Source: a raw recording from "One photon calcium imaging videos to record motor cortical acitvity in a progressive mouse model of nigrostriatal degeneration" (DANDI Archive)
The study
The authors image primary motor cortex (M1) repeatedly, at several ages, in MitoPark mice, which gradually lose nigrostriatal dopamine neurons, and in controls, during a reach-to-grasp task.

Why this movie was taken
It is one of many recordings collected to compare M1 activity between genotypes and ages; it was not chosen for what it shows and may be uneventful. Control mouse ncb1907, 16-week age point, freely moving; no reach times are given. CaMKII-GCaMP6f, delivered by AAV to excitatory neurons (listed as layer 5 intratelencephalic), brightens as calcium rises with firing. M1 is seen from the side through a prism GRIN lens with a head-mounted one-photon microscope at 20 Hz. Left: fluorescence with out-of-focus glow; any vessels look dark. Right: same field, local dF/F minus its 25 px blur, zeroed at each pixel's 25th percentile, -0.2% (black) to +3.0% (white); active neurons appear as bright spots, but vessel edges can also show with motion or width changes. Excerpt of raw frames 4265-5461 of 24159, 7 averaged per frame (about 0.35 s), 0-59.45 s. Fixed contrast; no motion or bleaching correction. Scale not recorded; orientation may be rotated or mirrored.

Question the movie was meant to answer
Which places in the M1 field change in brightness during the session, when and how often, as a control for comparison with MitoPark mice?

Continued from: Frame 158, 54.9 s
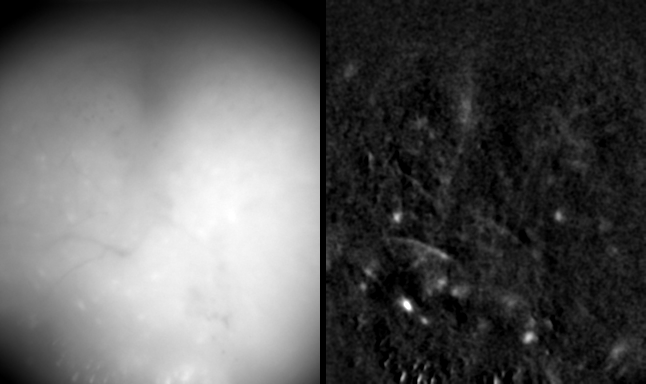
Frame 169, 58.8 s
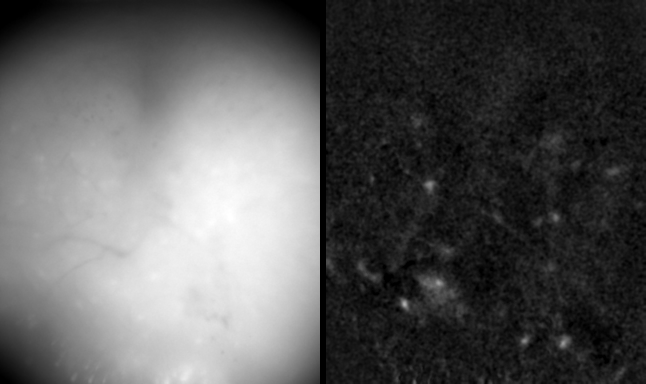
The surge gives way to staggered bursts, a lull and fresh recruitment. Across the field, one neuron flares by 55.6 s and its partner peaks around 56.3-56.7 s. Both dim stepwise to 58.1 s, starting before the vessel edges vanish, which fits calcium clearance. A cell above the vessel flares at 55.6-56.0 s and is nearly gone by 56.7 s. The cell that rebounded at 54.9 s has already disappeared by 55.6 s while the edges remain strong, so I now favour calcium over movement there.

The strongest source below the vessel shows two compact cores by 56.3 s. They fade together to 58.1 s, but only one is clear at 58.8 s. This strengthens the case for two touching neurons over one soma and dendrite, although the second may have been recruited late. At the lower margin the adjoining pair trades places again: the second cell fades after 56.0 s, and the original one fires a fresh burst that peaks near 57.4 s as most of the field is going quiet.

By 58.8 s, with weak edges, another neuron lights up above the vessel, haze swells around a core below it, and that lower-margin cell hands over to its neighbour, so activity is probably resuming.

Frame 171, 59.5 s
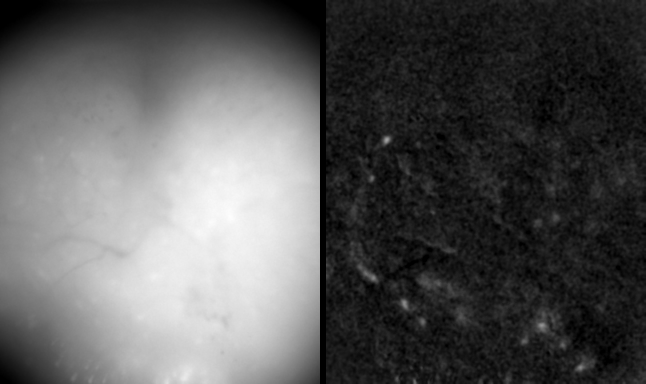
The resumed activity does not build into a surge: the active set turns over again while a movement passes. The neuron above the vessel, bright at 58.8 s, falls to about two-thirds by 59.1 s and about a third by 59.5 s. Halving in roughly 0.4 s is close to what GCaMP6f allows once firing stops (a half-decay near 0.3 s for a five-spike burst, inferred from PMC5138832), so clearance alone can explain it, although vessel edges surge at 59.1 s. The haze and core below the vessel dim in steps and stay low as the edges weaken, which also fits clearance, though movement may contribute.

The sharp cell farther above the vessel that has burst several times before lights up again at 59.1 s and stays bright as the edges fade, favouring a new burst. Near the lower margin, the earlier pair fades while a neighbouring core and a more distant source brighten by 59.5 s, probably by fresh recruitment, although movement there makes this less certain. The small cell below the vessel outlasts the haze, so it is probably still firing. The brighter curved band nearby is probably a vessel edge.

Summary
These excitatory M1 neurons report firing through GCaMP6f: spikes admit calcium, the reporter brightens, and clearance dims it over several hundred milliseconds to a second or longer. Over the minute, activity stays sparse and staggered: usually about 4-8 of the 60 brightest sites are lit at once. The active pattern has little left in common with itself after 5 s and nothing after 10 s, as in another clip of this mouse at 14 weeks. The widest recruitment, about 14 sites, comes at 24.2-25.9 s; smaller swells come at 3.5-5.6, 17-18 and 52-54 s, and many sites are also lit during the displaced first second. The strongest single signals, near 5% above baseline, come from a cell just below the vessel (24.5 s), a cell beside it (47.6 s, after a first burst at 43.4 s) and an elongated source below it (52-54 s). Lulls fall near 28.7, 32.2, 36.4 and 46.2 s. Most bouts last one to three seconds, but a few cells stay bright far longer, probably through repeated bursts: one below the vessel from 0 to about 13 s, a lower-margin cell from 22.8 to 31 s and another below the vessel from 39.6 to 45.9 s. Brief tissue movements recur throughout, and turnover continues to 59.5 s.

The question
Partly. Nearly all compact sites that change lie in the lower two-thirds of the field, above, below and beside the branching vessel and near the lower margin; the uppermost field is quiet apart from hazy patches. Above a 1% threshold, the typical bright site has about two bouts in the minute, lasting about 2 s each; several cells above the vessel have five to ten, and about a quarter to a third of sites have just one. Movement is strongest at 0-1.4, 16.8-18.5, 41.3-43.0, 45.5, 50.8, 54.9-55.6 and 59.1 s. The displacements are smaller than a cell, and almost all compact cells keep their time courses once the frames are realigned; haze and spots hugging the vessel remain less certain. Adjoining cells can merge into one spot, as at the lower margin after 53 s, so per-cell rates are approximate. One control excerpt, without reach times, cannot show a genotype difference or link activity to reaching.

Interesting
1. A small group of separate cells above the vessel fires together repeatedly, around 15.0, 21.0-21.7, 24.5-25.5 and 50.0-51.1 s. The cell that comes last at 21.7 s comes first at 24.5 s, so shared input is likelier than a fixed chain. Their co-activity exceeds that of time-shifted traces and survives movement correction, and across all sites, pairs that co-vary in the first half of the clip tend to do so in the second. Confidence is moderate, because the group was picked after viewing and neighbours share blurred light. The full session, aligned to reaches, would test it.

2. Some neurons stay bright for many seconds while neighbours flash briefly. This could reflect different inputs, excitability or cell types. I am fairly confident of the difference in duration, but not of its cause. Deconvolved traces, repeated sessions and projection-specific labelling could test it.

3. One cell above the vessel fires at 38.8, 40.6 and 48.6 s with a process on the same side, and each time the process nears baseline or loses a larger share of its peak before the body does. Somatic calcium signals are also slower than dendritic ones in other layer 5 neurons (PMC6974354), so back-propagating spikes loading a thin dendrite that clears quickly is plausible. Confidence is moderate to low, since dim processes reach the noise sooner and blur could mislead. Two-photon imaging with sparse labelling, comparing normalised soma and dendrite decays, would test it.

